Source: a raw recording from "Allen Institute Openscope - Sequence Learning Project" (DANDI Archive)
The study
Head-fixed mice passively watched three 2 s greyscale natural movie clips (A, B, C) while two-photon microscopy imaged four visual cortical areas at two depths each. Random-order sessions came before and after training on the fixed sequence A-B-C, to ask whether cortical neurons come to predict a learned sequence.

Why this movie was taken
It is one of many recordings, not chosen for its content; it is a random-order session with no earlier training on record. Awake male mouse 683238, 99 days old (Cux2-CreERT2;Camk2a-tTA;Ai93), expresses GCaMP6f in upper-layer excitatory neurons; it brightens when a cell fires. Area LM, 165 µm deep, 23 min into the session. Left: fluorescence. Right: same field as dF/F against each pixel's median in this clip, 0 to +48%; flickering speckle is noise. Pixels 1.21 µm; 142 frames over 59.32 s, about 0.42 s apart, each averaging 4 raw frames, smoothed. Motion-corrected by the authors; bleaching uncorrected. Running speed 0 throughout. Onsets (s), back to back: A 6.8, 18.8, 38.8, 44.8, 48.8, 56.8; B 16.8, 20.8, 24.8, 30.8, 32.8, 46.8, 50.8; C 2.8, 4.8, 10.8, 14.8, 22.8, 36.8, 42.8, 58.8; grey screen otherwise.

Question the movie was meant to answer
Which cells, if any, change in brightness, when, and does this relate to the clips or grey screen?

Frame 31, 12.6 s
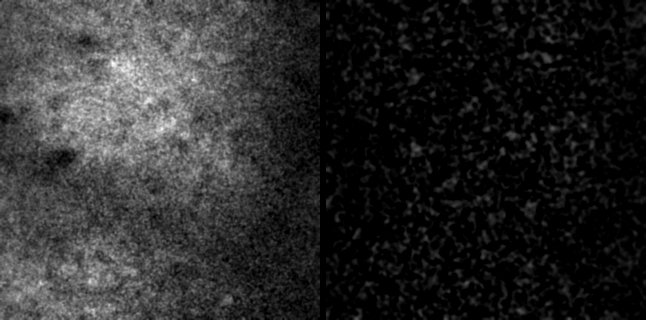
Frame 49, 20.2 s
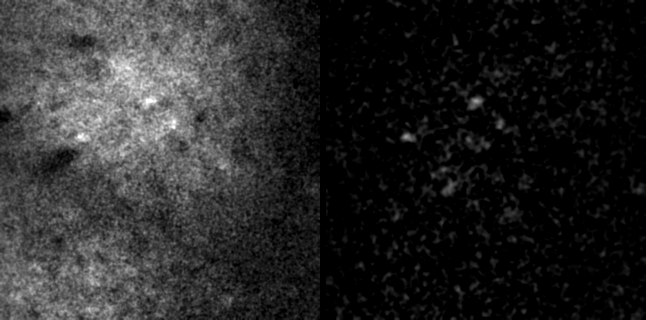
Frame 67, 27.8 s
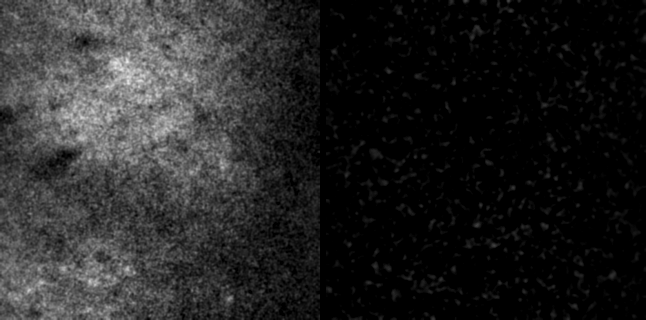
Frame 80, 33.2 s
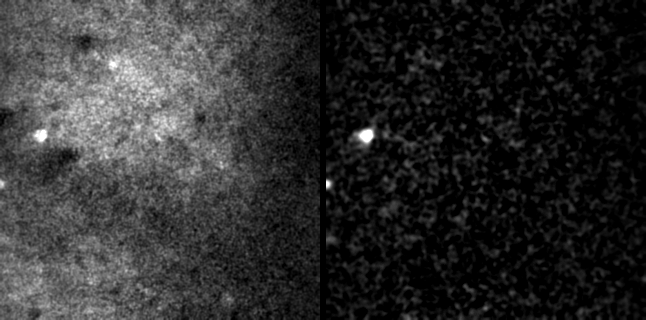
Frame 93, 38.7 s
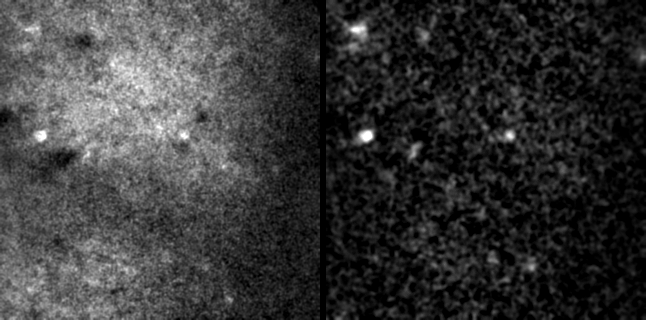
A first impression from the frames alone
A hidden end-of-C ensemble: the same separated cells light up together as C finishes. Seen: at 16.8 s (end of the fourth C) and 38.7 s (1.9 s into a later C), matching positions are active together in two frames 22 s apart: the neuropil soma, the soma on the inner side of the vessel, the soma on its outer side and a source near the upper border. Strengths differ, and the outer soma and upper source are faint at 16.8 s. Weaker parts recur at the same phase: the inner vessel soma and a trace of the upper source at 6.7 s, and a trace of the inner soma at 12.6 s. The next stimulus differed (A, B or grey), so the event follows the end of C rather than predicting a particular successor. The notes treat these cells mostly singly and may merge the two somas flanking the vessel; the bright one at 16.8 s is on the inner side, the waves of 37 to 41 s on the outer side. Inference: a late C feature recruits a distributed group whose members join with variable probability.

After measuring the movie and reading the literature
Same neurons fire as movie clip C ends
In one minute of recording from one mouse, three separate spots in visual cortex each brightened at the end of 2 to 4 of 7 showings of movie clip C and at none of 22 other clip or grey-screen endings, but a one-minute recording of the same field four days later showed the response much weaker or gone.

What could not be tested comes first: the clip's frames, gaze, pupil and the rest of the session were not available, so the cause of the response is inference.

The first reader saw four separated sources brighten together as clip C ended, at 16.8 and 38.7 s. Three hold up. The inner vessel-edge source passes z 4 at 3 of 7 C ends, the neuropil soma at 2 and the upper source at 4, against 0 of 22 A, B or grey ends for each. Leaving out the two prompting trials, p is 0.0005 to 0.016. The upper source also fires earlier in C, at 5.5 s. The outer vessel soma is not a member: it fires in A and B too.

A whole-field search found three more late-C sources. Five of 62 sources pass a strict late-C rule, family-wise p 0.0085, though the neuropil soma does not and other phases have selective sources too, up to three. Two members usually peak a frame earlier, so this is at least two moments of the clip.

Could processing have made it? Image shift is at most 0.3 px at these frames and there are no matching negative events. Averaging four raw frames blurs timing to 0.42 s, so a response to C's own offset is not excluded for inner, neuropil and upper. The one-minute excerpt leaves seven usable C trials. The median baseline is common to all clips and cannot create C-locking.

The response comes whether C, A or B follows, in a mouse with no training on record, so prediction is not needed. Strong trials coincide across the six, but the rest of the field is also brighter then (r about 0.7). Removing that leaves a correlation of 0.18, p 0.064. A bound ensemble is not shown.

The same field four days later registers at r 0.94, and 9 of 47 sources recur against 1.0 by chance. There, 1 of 42 source-trials passes z 4 at C ends, against 18 of 42 before; the group difference is p 0.09. Scaled to that day's noise, five of the six would have been detectable in two to four trials, the upper source in one. Against complete loss, (206,266) keeps a late-C bias, p 0.0058. Drift, state, a small focal change and training cannot be told apart.

Sparse, timed movie episodes with varying gain are known in V1 (PMC8397750), as is their drift (PMC8397766). What remains is one small example in LM.

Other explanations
1. Response to C's own offset or the cut: 20%. For: inner, neuropil and upper peak in frames that straddle the change; frames last 0.42 s and I do not know if time stamps mark frame start or centre. Against: (220,59) and (147,192) fire 0.4-0.6 s before the end, and inner at 38.7 s is at baseline in the next frame. Generic offset excluded: 0 of 22 A/B/grey ends.
2. Prediction of the next stimulus: <5%. Random order, no training on record, occurs before C, A, B.
3. Shared gain, arousal or gaze as source of the co-variation: about 70%. Six-source amplitude v global brightness r 0.72, v other sources r 0.73, n = 7 trials. It does not by itself explain C-specific timing.
4. Motion, focus or vessel-edge artefact: <5%. Inner and upper sources are elongated, so may be partial somata or processes.
5. Chance: <3% for timing (held-out p 0.0005-0.016; family-wise 0.0085); not excluded for the ensemble claim.

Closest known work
Nearest: PMC8397750 (opened at passages), Xia et al. 2021, mouse V1 L2/3: natural-movie responses are sparse episodes fixed in movie time, stochastic across trials, with coordinated gain changes across weeks and overlapping episodes shared by neurons. Same: episode timing, variable gain, change between sessions. Differs: V1 not LM, 30 s movie, GCaMP6s, weekly sessions. Left as new: only the example itself, in LM, with 2 s clips in random order.
PMC8397766 (opened at passages), Marks and Goard 2021: natural-movie responses in V1 drift across sessions; single response events grow or decay. Differs: V1.
PMC10619982 (opened at passages): 97% of thalamo-cortical visual neurons (LGN, V1, AM-PM) have movie selectivity, intact in immobile mice. Differs: LM not named.
PMC8376248 (opened at passages): stable and single-session ensembles in mouse visual cortex L2/3; under half of neurons stay active across two sessions. Differs: not tied to a clip phase.
PMC4534383 (abstract only): shared variability as multiplicative gain plus additive offset.

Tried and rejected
Outer vessel soma as a member: rejected. Second upper source (96,35): z 5.4 at 38.7 s but 2.7 at 16.8 s, dropped. Within-C shuffle on the reader's own cells (r 0.71, p 0.004): circular, as they were chosen for being bright together. Held-out correlation of the six (r 0.36, p 0.012): does not remove gain. A day+4 source near the vessel (frame 28) maps about 18 px from the inner cell by the registration offset: another cell. My first wording, that the sources fire only at the end of C and are silent four days later, was too wide: see upper at 5.5 s and (206,266) on day+4. Outer and a neighbour had nominal day+4 late-C p of 0.025 and 0.004 with peaks only z 3.6 and 2.3: too weak to count as events, but against a clean loss.

